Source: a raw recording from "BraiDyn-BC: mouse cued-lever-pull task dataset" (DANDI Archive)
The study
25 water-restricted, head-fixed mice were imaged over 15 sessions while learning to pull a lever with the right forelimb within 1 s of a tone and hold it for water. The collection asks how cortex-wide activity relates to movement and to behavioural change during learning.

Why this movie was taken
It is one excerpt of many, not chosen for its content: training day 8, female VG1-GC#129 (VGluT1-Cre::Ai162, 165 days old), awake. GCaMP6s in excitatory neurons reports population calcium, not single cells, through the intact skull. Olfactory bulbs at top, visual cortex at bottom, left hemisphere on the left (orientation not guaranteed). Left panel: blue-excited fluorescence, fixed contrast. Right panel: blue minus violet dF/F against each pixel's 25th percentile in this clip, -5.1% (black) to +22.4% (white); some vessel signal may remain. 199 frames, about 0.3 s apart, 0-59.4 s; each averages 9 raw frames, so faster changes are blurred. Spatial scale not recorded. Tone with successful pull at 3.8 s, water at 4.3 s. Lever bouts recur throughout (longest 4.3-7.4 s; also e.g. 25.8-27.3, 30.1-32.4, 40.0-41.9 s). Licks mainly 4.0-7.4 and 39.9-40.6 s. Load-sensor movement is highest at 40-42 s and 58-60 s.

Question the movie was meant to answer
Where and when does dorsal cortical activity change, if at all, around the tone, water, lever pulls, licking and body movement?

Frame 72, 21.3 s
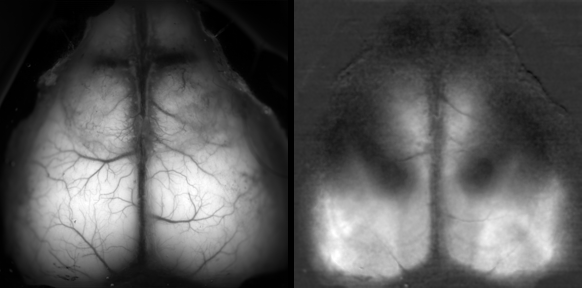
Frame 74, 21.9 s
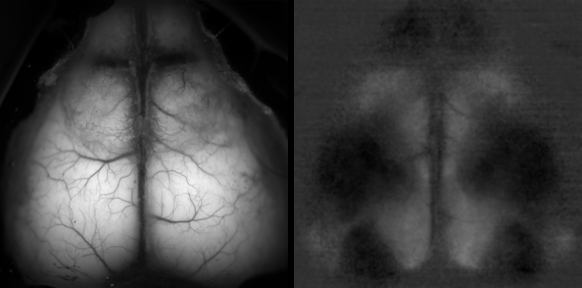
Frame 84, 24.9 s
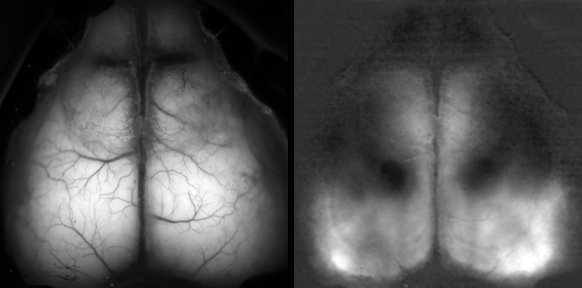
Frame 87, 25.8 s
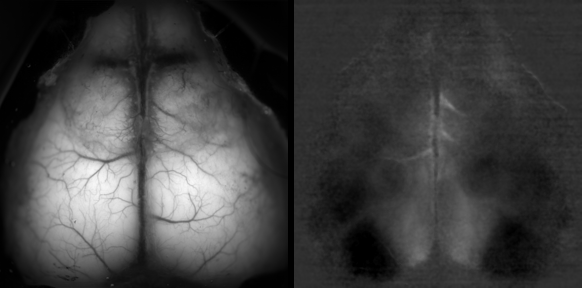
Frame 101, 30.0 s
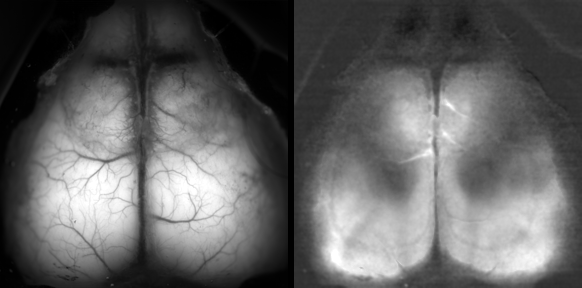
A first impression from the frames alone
The visual core disengages from the rim as a repeatable, sharply bounded territory. Seen: at 21.0, 21.9, 25.8, 39.0 and 52.2 s a similar pair of dark patches appears, while a medial wedge continuous with the retrosplenial strip stays brighter. At 21.0 and 39.0 s an arc also runs around the front of the patch. The repeated shape suggests an anatomical unit rather than random spread. Inference: it could be V1, or one retinotopic part of V1, losing thalamic drive while higher visual and retrosplenial areas are held up by cortico-cortical or pulvinar (LP) input. If so, higher visual areas would be running briefly without their main cortical input.

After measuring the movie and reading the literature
Visual core dims while midline cortex stays active
In a head-fixed mouse working in the dark, a central patch of visual cortex dimmed relative to the cortex nearer the midline 14 times in one minute, on both sides of the brain each time, though other patches of cortex fluctuate against their neighbours just as strongly.

Two things came out against the finding as written. The proposed cause, lost thalamic drive with the rim held up by other inputs, cannot be tested here and what bears on it is unfavourable. And a displaced-seed control shows that the V1-like patch is not the strongest local unit: other posterior seeds dip against their surroundings by up to 4.1%, the core by 1.4-1.9%.

What is seen is narrower. Core activity falls below the medial rim 14 times in this minute, on both sides in 14 of 14; core below zero with medial above zero in 9 of 14. The patches are plain to the eye, do not come from drift, and appear in the blue-only panel. Unlisted dips chosen from the opposite hemisphere reproduce the shape, as do two other sessions of this mouse. The strict form occurs in 4 of 5 other movies, 28 of 54 dips in all six, and in none of 2 in mouse GC#63. I claim nothing beyond these four mice.

The 'sharply bounded' part is half right. Edges are graded and the front is often open. Medial and lateral border positions recur near the same place in three sessions of one mouse, while the anterior side does not, and dissimilarity averaged round the contour goes on rising outside it. V1 identity is inferred from position; a field-sign map is needed.

The event is not confined to visual cortex. Medial frontal cortex is above zero at 12 of 14 dips and somatosensory cortex below zero at 10 of 14. I read it as a medial network active while lateral primary sensory areas are quieter. Dips come before bursts, after them, or near none. The task was in darkness, and the core did not decay reliably faster than the rim when bursts were chosen on the rim, in any of six movies. Eye closure is untested: this session has no video.

Could processing make it? Averaging nine raw frames (0.3 s) blurs timing, so onset order and decay are weakly tested, but it would not create a bilateral spatial pattern. Projection through intact skull blurs borders and cannot separate layers. The 25th-percentile zero comes from this one-minute excerpt and affects counts of 'below zero'. The excerpt also limits frequency claims.

The source passages I read do not report the event. The nearest paper opened is PMC10120783, on state-dependent coupling among wide-field areas including retrosplenial and visual nodes; PMC11116703 shows area-confined components. What remains new is a description of single events, not a new principle.

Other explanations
1. One eccentricity part of V1, not the whole (about 0.4, compatible). For: small dark disc in GC#122, graded and incomplete border. Test needed: field-sign map; cannot be run here.
2. Withdrawn thalamic drive with the rim sustained by LP or cortico-cortical input (about 0.07). For: V1 and medial rim dissociate. Against: darkness; no reliable decay difference with medial-selected bursts in any of 6 movies, all p>0.2; dips also before bursts; somatosensory cortex low too. Tests needed: thalamic recording, 30 Hz data; cannot be run here.
3. No special unit: ordinary regional fluctuations, each region dipping against its neighbours at times (about 0.3, overlaps with the best explanation). For: displaced-seed control. Against: medial and lateral border positions repeat over three sessions of one mouse.
4. Eye closure, eye movement or pupil change altering leaked excitation light (about 0.1). Against: somatosensory and medial frontal cortex take part. No video exists for this session, so untested.
5. Haemodynamic or subtraction artefact (about 0.05). Against: blue-only r=0.97, shape does not follow vessels. Violet alone was not available.
6. Per-pixel 25th-percentile zero (about 0.05 as sole cause). It sets what counts as 'below zero', so the 9-of-14 count depends on it; a fixed offset cannot make the contrast change sign in time.

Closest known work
Nearest: PMC10120783 (opened in passages): wide-field ICA nodes in awake mice at rest and in locomotion, with retrosplenial-visual coupling changing at locomotion starts. Same: areas with state-dependent, partly independent signals, including medial versus visual nodes. Differs: correlations over behavioural periods, not single events. What is left as new: only the description of individual bilateral events in this dataset.
PMC11116703 (opened in passages): group ICA gives area-confined components, less correlated awake than in anaesthesia. Differs: main interest is anaesthesia.
PMC7179949 (opened in passages): LocaNMF finds separate components within V1. Differs: task-evoked, a method.
PMC5218535 (opened in passages): V1 ringed by higher visual areas reaching into retrosplenial cortex. Differs: visual stimulation.
PMC5328594 (opened in passages): spontaneous cortical motifs, awake and anaesthetised. Differs: spike-linked maps.
PMC9671502 (opened in passages): self-initiated lever pulls with pre-movement cortical changes, less so in visual cortex. Differs: no core-versus-medial contrast in what I read.

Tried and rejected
Whole-patch Dice: mask leaked forward. Faster core decay: seen with core-aligned averages and significant with core-selected bursts in one movie (day 6, p=0.041), but in no movie with medial-selected bursts. 'Dips follow burst offset': 4 of 14 near no listed burst, 5 before one. 'Sharp complete rim': not supported. V1 core as the strongest local unit: control went against it. Burst-aligned average in a check crashed and was redone. My first 8-of-9 somatosensory count used hand-picked frames; replaced by all 14 dips. Last literature search was refused, so the search is not exhaustive.

